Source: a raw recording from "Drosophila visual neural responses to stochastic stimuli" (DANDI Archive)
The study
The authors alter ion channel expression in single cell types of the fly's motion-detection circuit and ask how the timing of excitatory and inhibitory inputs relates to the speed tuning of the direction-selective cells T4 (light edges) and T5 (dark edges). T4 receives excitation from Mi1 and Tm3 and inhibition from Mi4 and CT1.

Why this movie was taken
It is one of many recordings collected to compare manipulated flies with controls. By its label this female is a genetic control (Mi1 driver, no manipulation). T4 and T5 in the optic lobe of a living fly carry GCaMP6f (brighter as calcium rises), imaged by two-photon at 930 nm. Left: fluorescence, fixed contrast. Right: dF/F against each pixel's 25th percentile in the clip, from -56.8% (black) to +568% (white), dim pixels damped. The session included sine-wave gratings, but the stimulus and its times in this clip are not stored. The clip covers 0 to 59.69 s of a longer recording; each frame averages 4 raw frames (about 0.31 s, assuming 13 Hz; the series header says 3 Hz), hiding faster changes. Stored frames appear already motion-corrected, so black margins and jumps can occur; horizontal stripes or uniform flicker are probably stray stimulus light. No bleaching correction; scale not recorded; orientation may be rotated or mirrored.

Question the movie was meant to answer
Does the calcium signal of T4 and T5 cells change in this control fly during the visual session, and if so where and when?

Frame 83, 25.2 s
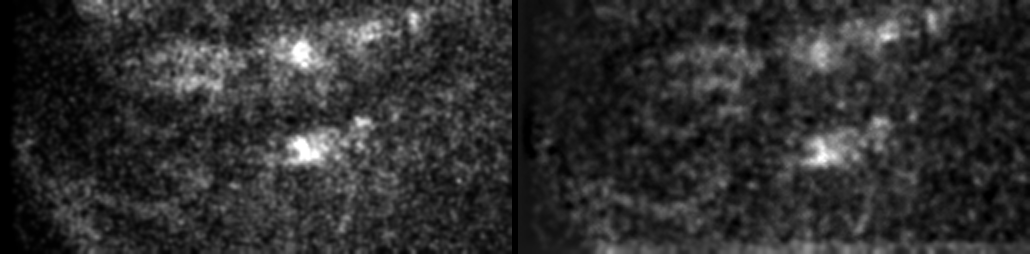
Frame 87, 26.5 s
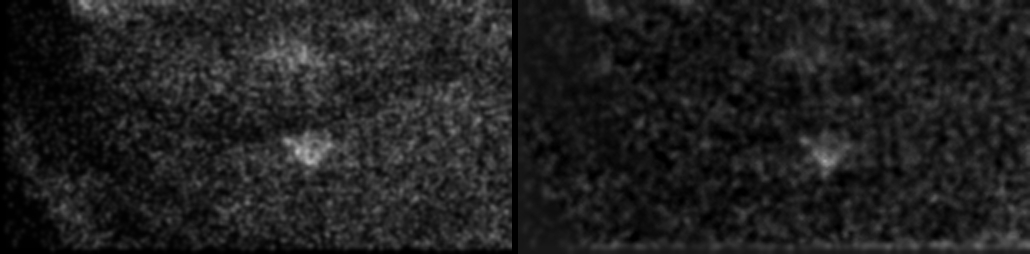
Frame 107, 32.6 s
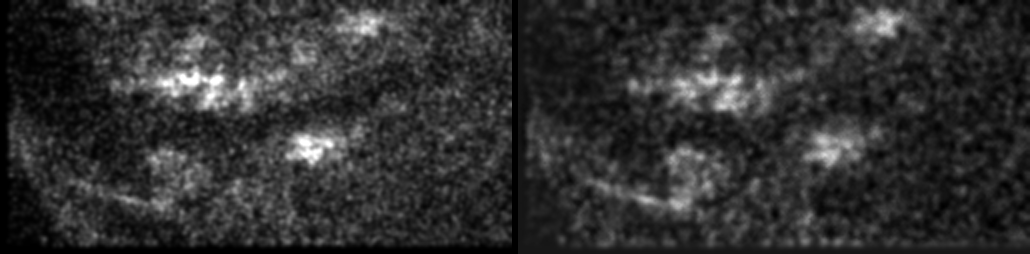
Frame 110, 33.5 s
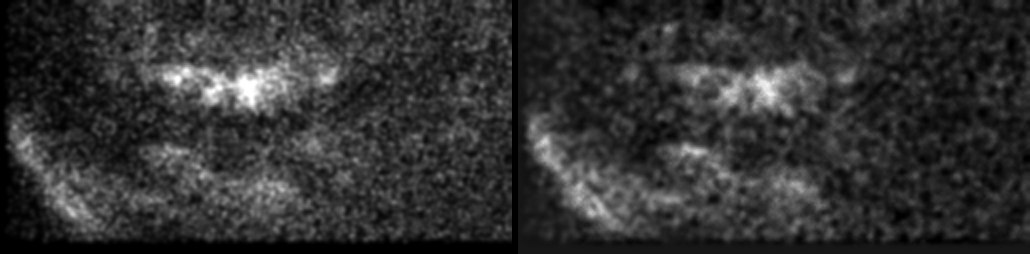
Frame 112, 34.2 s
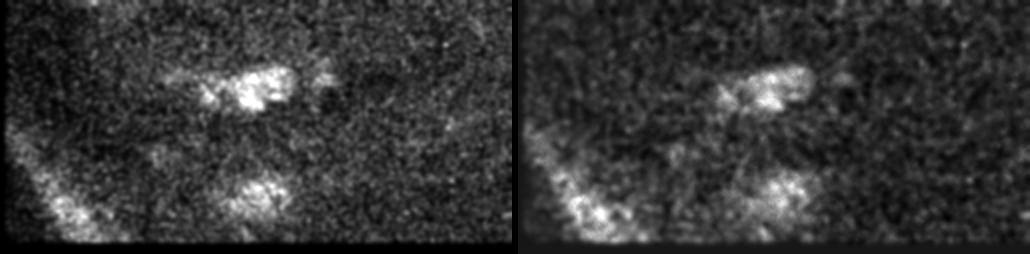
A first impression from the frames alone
The same group of sites fires in the dimming bout and again about 7 s later, before the next brightening. Seen: at 25.2-25.5 s three sites are active together: a lower cluster under the seam, an upper spot opposite it and an upper spot toward the far end. At 32.3-32.6 s the lower cluster and the far upper spot return at nearly the same places, with a weaker central upper spot, while the strip and neurite line start separately. The lower site also flashes alone near 4.9 s and is faint at 27-30 s. At 51.1 s the central upper spot flashes with a faint mark at the lower site. These sites are mostly silent during the strip-tuft-margin sweeps. Inference: the third bout may be two overlapping responses, one from an ensemble favouring dark or darkening phases (perhaps T5-weighted) and one from the brightening sweep. That would explain why the far end seemed to lead that bout. Spontaneous co-activation, or a display element that barely changes stray light, is also possible.

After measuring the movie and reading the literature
Same two spots respond twice, probably to edges
In one fly's motion-detecting cells, two small spots light up together as the screen darkens and again seven seconds later as it brightens, probably because moving edges cross the part of the view that they serve, although the stimulus record needed to prove this is missing.

What cannot be tested comes first: there is no stimulus log, no T4-only or T5-only recording, and only one pass through each stimulus window. Cause and cell identity are therefore inferred.

What is seen is solid but small: two sites, two events, one fly. The lower cluster rises from 64 to 362 at 25.5 s and 280 at 32.6 s; the far upper spot rises from 51 to 210 and 203 in the same frames. Both return to within about 4 pixels, and their local patterns match at 0.92 and 0.85. The central upper spot is weak and differently shaped the second time and fires in other bouts. The two main sites correlate at 0.90, but at 0.39 without these events, so lasting coupling is not shown.

The sites probably respond to moving edges. Recordings from different flies share a timetable of brightening and dimming. In 3 of 4 other responsive flies, activity crosses the tissue one way in the first brightening and dimming and the other way in the next pair. Mirrored timing between the first dimming and second brightening survives a spatial null in 3 of 4 testable flies, including this one. In this fly, the lower site ends a travelling response in the dimming bout.

Several measurements oppose a simple returning edge. Along this fly's lower band the order is right to left in 3 of 3 measurable bouts, with no reversal, and the upper band shows no clear order in the two bouts concerned. Companion timing tests pass in only 1, 2 and 2 of 5 flies, and in none here. The paired pattern appears above chance in 0 of 5 other movies and only marginally here (11 tiles against 4.1, p=0.07). I withdraw the returning edge as the favoured reading and keep moving edges at about 70%.

The reader's two-response idea stays possible: the lower site fades as the strip, tuft and margin rise, but onsets differ by only one or two frames. A dark-favouring ensemble is unlikely: within this clip the sites answer 1 of 2 dimmings and, almost as strongly, 1 of 3 brightenings. The brief dark-screen flashes may be spontaneous.

Four-frame averaging can fake simultaneity, coarse pixels can mix layers, and the excerpt can fake exclusivity; none explains the repeated positions.

Opening T4/T5 recordings with ON and OFF edges is reported elsewhere (PMC13211874). The source paper could not be read. Nothing new is established: a well-seen, probably ordinary visual response whose exact trigger is unproven.

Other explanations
Two overlapping responses in the third bout (the first reader): about 40%, weaker than I first wrote. Onsets are 31.7 s (far right), 32.0 s (far upper, lower, central upper, strip), 32.3 s (arbor, tuft) and 32.9 s (margin), one or two frames apart, so two starts are barely resolved. For: the lower site fades as the strip, tuft and margin rise.

OFF-favouring or T5-weighted ensemble: about 10%. In this clip the two sites respond in 1 of 2 dimmings and nearly as strongly in 1 of 3 brightenings. One silent dimming cannot exclude it for dark edges of one direction.

Spontaneous co-activation: about 10% for the two main events, raised because the pair does not recur above chance in other flies. It remains open for the dark-screen flashes at 2.5-4.9 and 50.8 s.

Stray light, motion or display artefact: about 1%; compact sites, stable position, peaks when off-tissue light is near minimum.

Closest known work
Nearest: PMC13211874 (opened). T4/T5 recordings always started with ON and OFF edges moving in four directions, used to pick T4 and T5 axon terminals. Same kind of response if this clip is such an opening sequence, which is inferred. Left as new: nothing established; only an unexplained pairing in one fly.

PMC10522332 (opened): T4-dominant and T5-dominant regions are sorted by light versus dark edge responses. No paired sites in the passages read.

PMC5582866 (opened): T4 and T5 of one preferred direction share a lobula plate layer; selectivity about 0.8 for ON and OFF edges. The local order in this fly's lower band (3 of 3 bouts the same way) is compatible with that.

PMC5047565 (opened): gratings activate distinct lobula plate regions; no edge sequence in the passages read.

PMC8371135 (opened): contrast opponency in T5 inputs; background.

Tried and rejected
First draft claims withdrawn: recurrence in 2 of 5 movies (0 of 5 against a null); a light edge 'coming back' over these sites (local order against); clearly separate fronts in the third bout (one or two frames apart).

Excess co-active tiles in the two windows, loose rule: 38 versus 21 expected here; 131 versus 129, 9 versus 8, 83 versus 58, 3 versus 9 and 0 versus 0 elsewhere. Against shifts, the overlap is p=0.034 here and 0.007 in 15982625, but 0.41 and 0.37 in two others.

15983103 fails part of the sweep pattern (rho -0.05 and -0.49 in the first two bouts). 15982595 has 14 displaced or dark frames, masked, overlapping 25.5-26.5 s. 15983086 barely responds. A registration call failed on an unsupported argument and was replaced by a shift search.

Data handling: averaging 4 raw frames (0.31 s) can make quick successive responses look simultaneous; smoothing and tiles 8 raw pixels wide can mix layers; taking 780 of 12762 raw frames leaves each window once and can make the sites look exclusive. None of these would put bright compact signals at the same two places twice.

